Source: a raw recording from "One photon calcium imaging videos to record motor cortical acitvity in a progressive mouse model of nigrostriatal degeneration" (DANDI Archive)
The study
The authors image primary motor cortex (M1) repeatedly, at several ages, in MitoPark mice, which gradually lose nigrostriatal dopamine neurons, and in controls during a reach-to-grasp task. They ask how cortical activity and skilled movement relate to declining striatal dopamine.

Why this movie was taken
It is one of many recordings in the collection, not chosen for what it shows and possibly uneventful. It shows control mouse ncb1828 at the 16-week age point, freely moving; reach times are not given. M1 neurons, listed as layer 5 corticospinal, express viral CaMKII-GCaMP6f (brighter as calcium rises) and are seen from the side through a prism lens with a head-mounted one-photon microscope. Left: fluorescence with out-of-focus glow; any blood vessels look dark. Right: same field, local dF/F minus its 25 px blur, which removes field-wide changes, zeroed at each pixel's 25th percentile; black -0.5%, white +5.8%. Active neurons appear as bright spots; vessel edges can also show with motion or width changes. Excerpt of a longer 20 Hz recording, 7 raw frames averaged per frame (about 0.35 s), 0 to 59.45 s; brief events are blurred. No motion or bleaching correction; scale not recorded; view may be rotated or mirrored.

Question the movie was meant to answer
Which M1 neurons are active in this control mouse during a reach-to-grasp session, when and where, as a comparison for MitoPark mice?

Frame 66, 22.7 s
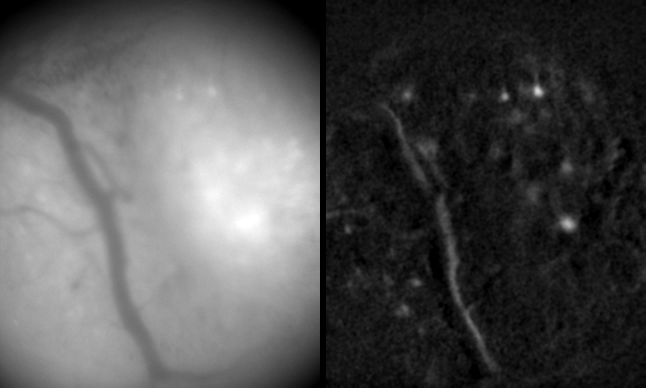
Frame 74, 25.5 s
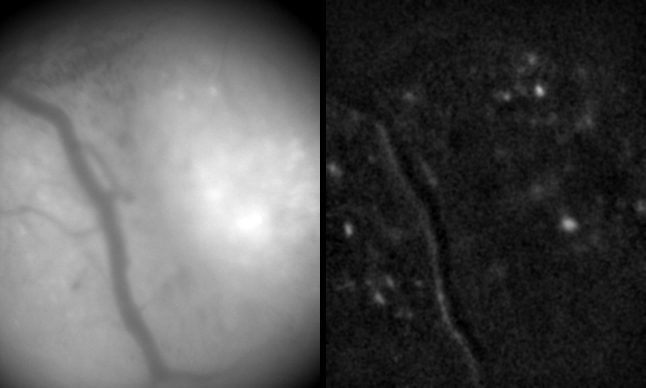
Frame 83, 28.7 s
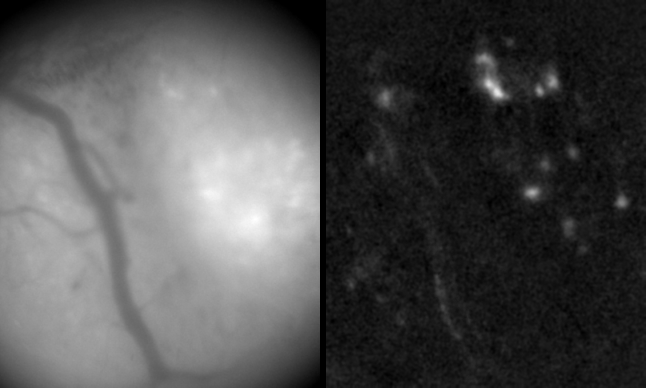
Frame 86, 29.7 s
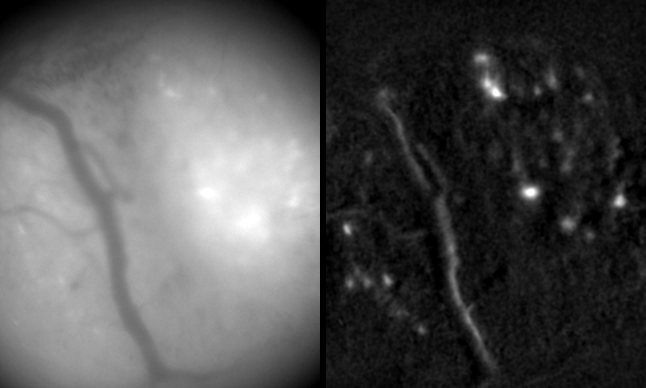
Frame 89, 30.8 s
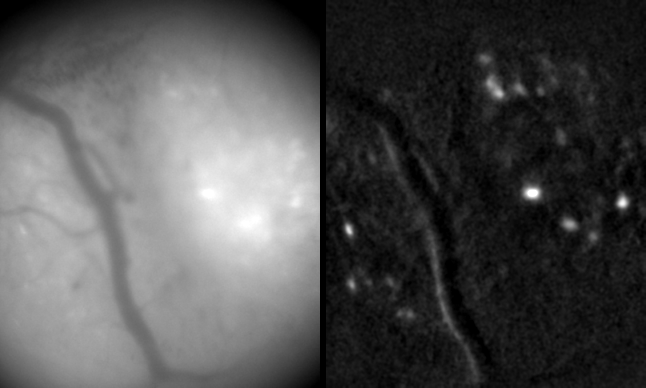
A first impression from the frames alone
Much the same row of neurons fires together twice about 6 s apart, each time during a tissue shift. Seen: compact neighbours in a row and the stronger cell above them brighten together near 23.8 and 29.7 s. One row member is silent the second time, and different nearby cells are active between. The vessel edge is bright on the same side both times, but similar shifts near 35 to 37 and 39.5 s do not recruit the row. Inference: common input tied to one kind of movement, not to movement in general. Their roughly equal depth could mean a shared laminar position, if the view is upright.

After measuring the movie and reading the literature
Row of motor cortex neurons fires together twice
In one minute from one healthy mouse, four motor cortex neurons in a row and a stronger one above them lit up within about a second of each other, and four of the five did so again six seconds later; image shift alone does not explain it, but its cause is unknown and the grouping was mostly gone two weeks later.

The tests that would decide the cause, alignment to reaches and repeats in the full recording, cannot be run on this clip, and the one available repeat, the same mouse two weeks later, came out mostly against a fixed group.

What is seen: four compact neurons in a row left of the large vessel, plus a stronger one about 50 px above, all brighten near 24 s (5 of 5 cells), and 4 of 5 again near 30 s. After subpixel registration peaks are 4-10% local dF/F over noise of about 0.3%; a static image moved by the measured shifts gives 1% or less. The fourth row cell is silent the second time (6.4% then 0.4%), and a neighbour fires only in between. The signals decay over seconds, as calcium does.

The picture needs two corrections. Members were also partly active near 10, 18 and 21 s, so this is a graded series rather than two isolated repeats. Onsets spread over 0.7-1.4 s. Of 14 shift peaks, 7 go with two or more of the five cells and 6 with none, including equal shifts at 35.3, 37.1 and 39.5 s. Shift is thus neither the cause nor a sufficient marker. That the difference is a kind of movement, or common input, is untested.

Is it more than chance? The group's correlation is high (r 0.59, p 0.0003), but it was picked by eye, and searches of shuffled data find compact groups as correlated. Two windows share 10 of 98 cells, the most in the clip (scan p 0.033), yet the z-scored scan is not significant (p 0.91). Of 9 cells recruited in both row windows, 5 lie far from the row, so the event is not local.

At 18 weeks, signals appear at all five positions, likely the same cells, but mean r falls to 0.17 and only 3 of 10 pairs exceed 0.2. A slight excess over random quintets (top 1.5-2%) is uncorrected.

Processing: averaging 7 frames hides order within 0.35 s. Local blur subtraction, also used in my traces, distorts correlation between close neighbours. Widefield imaging collapses depth along the line of sight, so the row may not lie in one plane. The excerpt is under 5% of the recording. None of these would by itself create joint rises that outlast the shifts, but they can make a selected pair look special. Upward-tapering cells suggest an upright view, an inference.

PMC9620742 found no correlated neighbours in layer 5B; visual cortex ensembles can be transient (PMC8376248); the source (PMC13252005) reports correlations and clusters but no row in passages read.

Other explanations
(1) Chance overlap of slow transients, picked by eye among about 100 cells and many windows: about 30%. For; loss at 18 weeks. Against: overlap scans (p 0.033 and 0 of 150), though these also do not isolate the row. (2) Lateral motion or focus artefact: about 3%. Against: simulation at most 1%; decays outlast shifts; equal shifts give nothing. Axial focus change was not tested. (3) One neuron's beaded process or shared scattered light: about 4%. Against: r4 drops out, changing amplitude ratios, separate firing at other times. (4) A row-shaped or laminar unit tied to one movement (first reader): about 3%. For: 4 of 5 random lower-left cells fall within 2 px in depth only 0.00035 of the time, but the group was noticed because it is a row, so this is not a fair p. Against: the co-active set spans other depths; no positive distance dependence of correlation over the field.

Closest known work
Nearest: PMC9620742 (opened): two-photon imaging of mouse forelimb motor cortex layer 5B; neighbouring neurons were not more correlated and there was no spatiotemporal clustering. Same: deep-layer M1 co-activity around movement. Differs: head-fixed, known movements. Left as new here: one example of a row co-firing, which is not shown to be more than a picked example. PMC13252005 (source, opened): same data; pairwise correlations and functional clusters; no row in passages read. PMC6757377 (opened): corticospinal neurons with the same spinal target are more synchronous; slices, spontaneous activity. PMC10175564 (opened): coactivation of corticospinal pairs in a pull task, changing with training. PMC8376248 (opened): visual cortex layer 2/3 ensembles, some stable for weeks, others transient; like the loss at 18 weeks. PMC12844889 (opened): spatially clustered co-activity of striatal neurons; other region. PMC10601372 (not opened, abstract only): layer 5a IT neurons stably encode skilled movement.

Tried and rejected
TESTS NEEDED BUT NOT RUN: alignment to reach times or video (none supplied); repeats in the full recording (the clip is raw frames 12601-13797 of 25697, under 5%); onset order at 20 Hz (only 7-frame averages available); axial focus control. RUN AND AGAINST the reading: z scan p 0.91; best-compact-group shuffles up to r 0.80; no positive distance dependence (-0.086 at 7-20 px, partly a background-subtraction effect, then about 0); event counts per window not above shuffle (p 0.205); no field-wide locking to shift in any of six movies; loss at 18 weeks. WEAK OR QUALIFIED: at 18 weeks the group's r 0.17 is in the top 1.5-2% of random quintets, but uncorrected for the several groupings tried. Cell identity across weeks is likely, not proven: the position search is permissive (88 of 98 sites find some signal); nearest-ROI matching gives 47 of 98 against 10-12 by chance; r1 and r2 reach only 2%. Pair correlations persist weakly overall (rho 0.09, p 0.0055); other quintets with r above 0.25 at 16 weeks average about 0 to 0.07 at 18 weeks. The derivative-based best-group scores centred in the upper left were not inspected or used. Scripts: a check failed on a library argument; a check returned nothing and was rerun as checks.

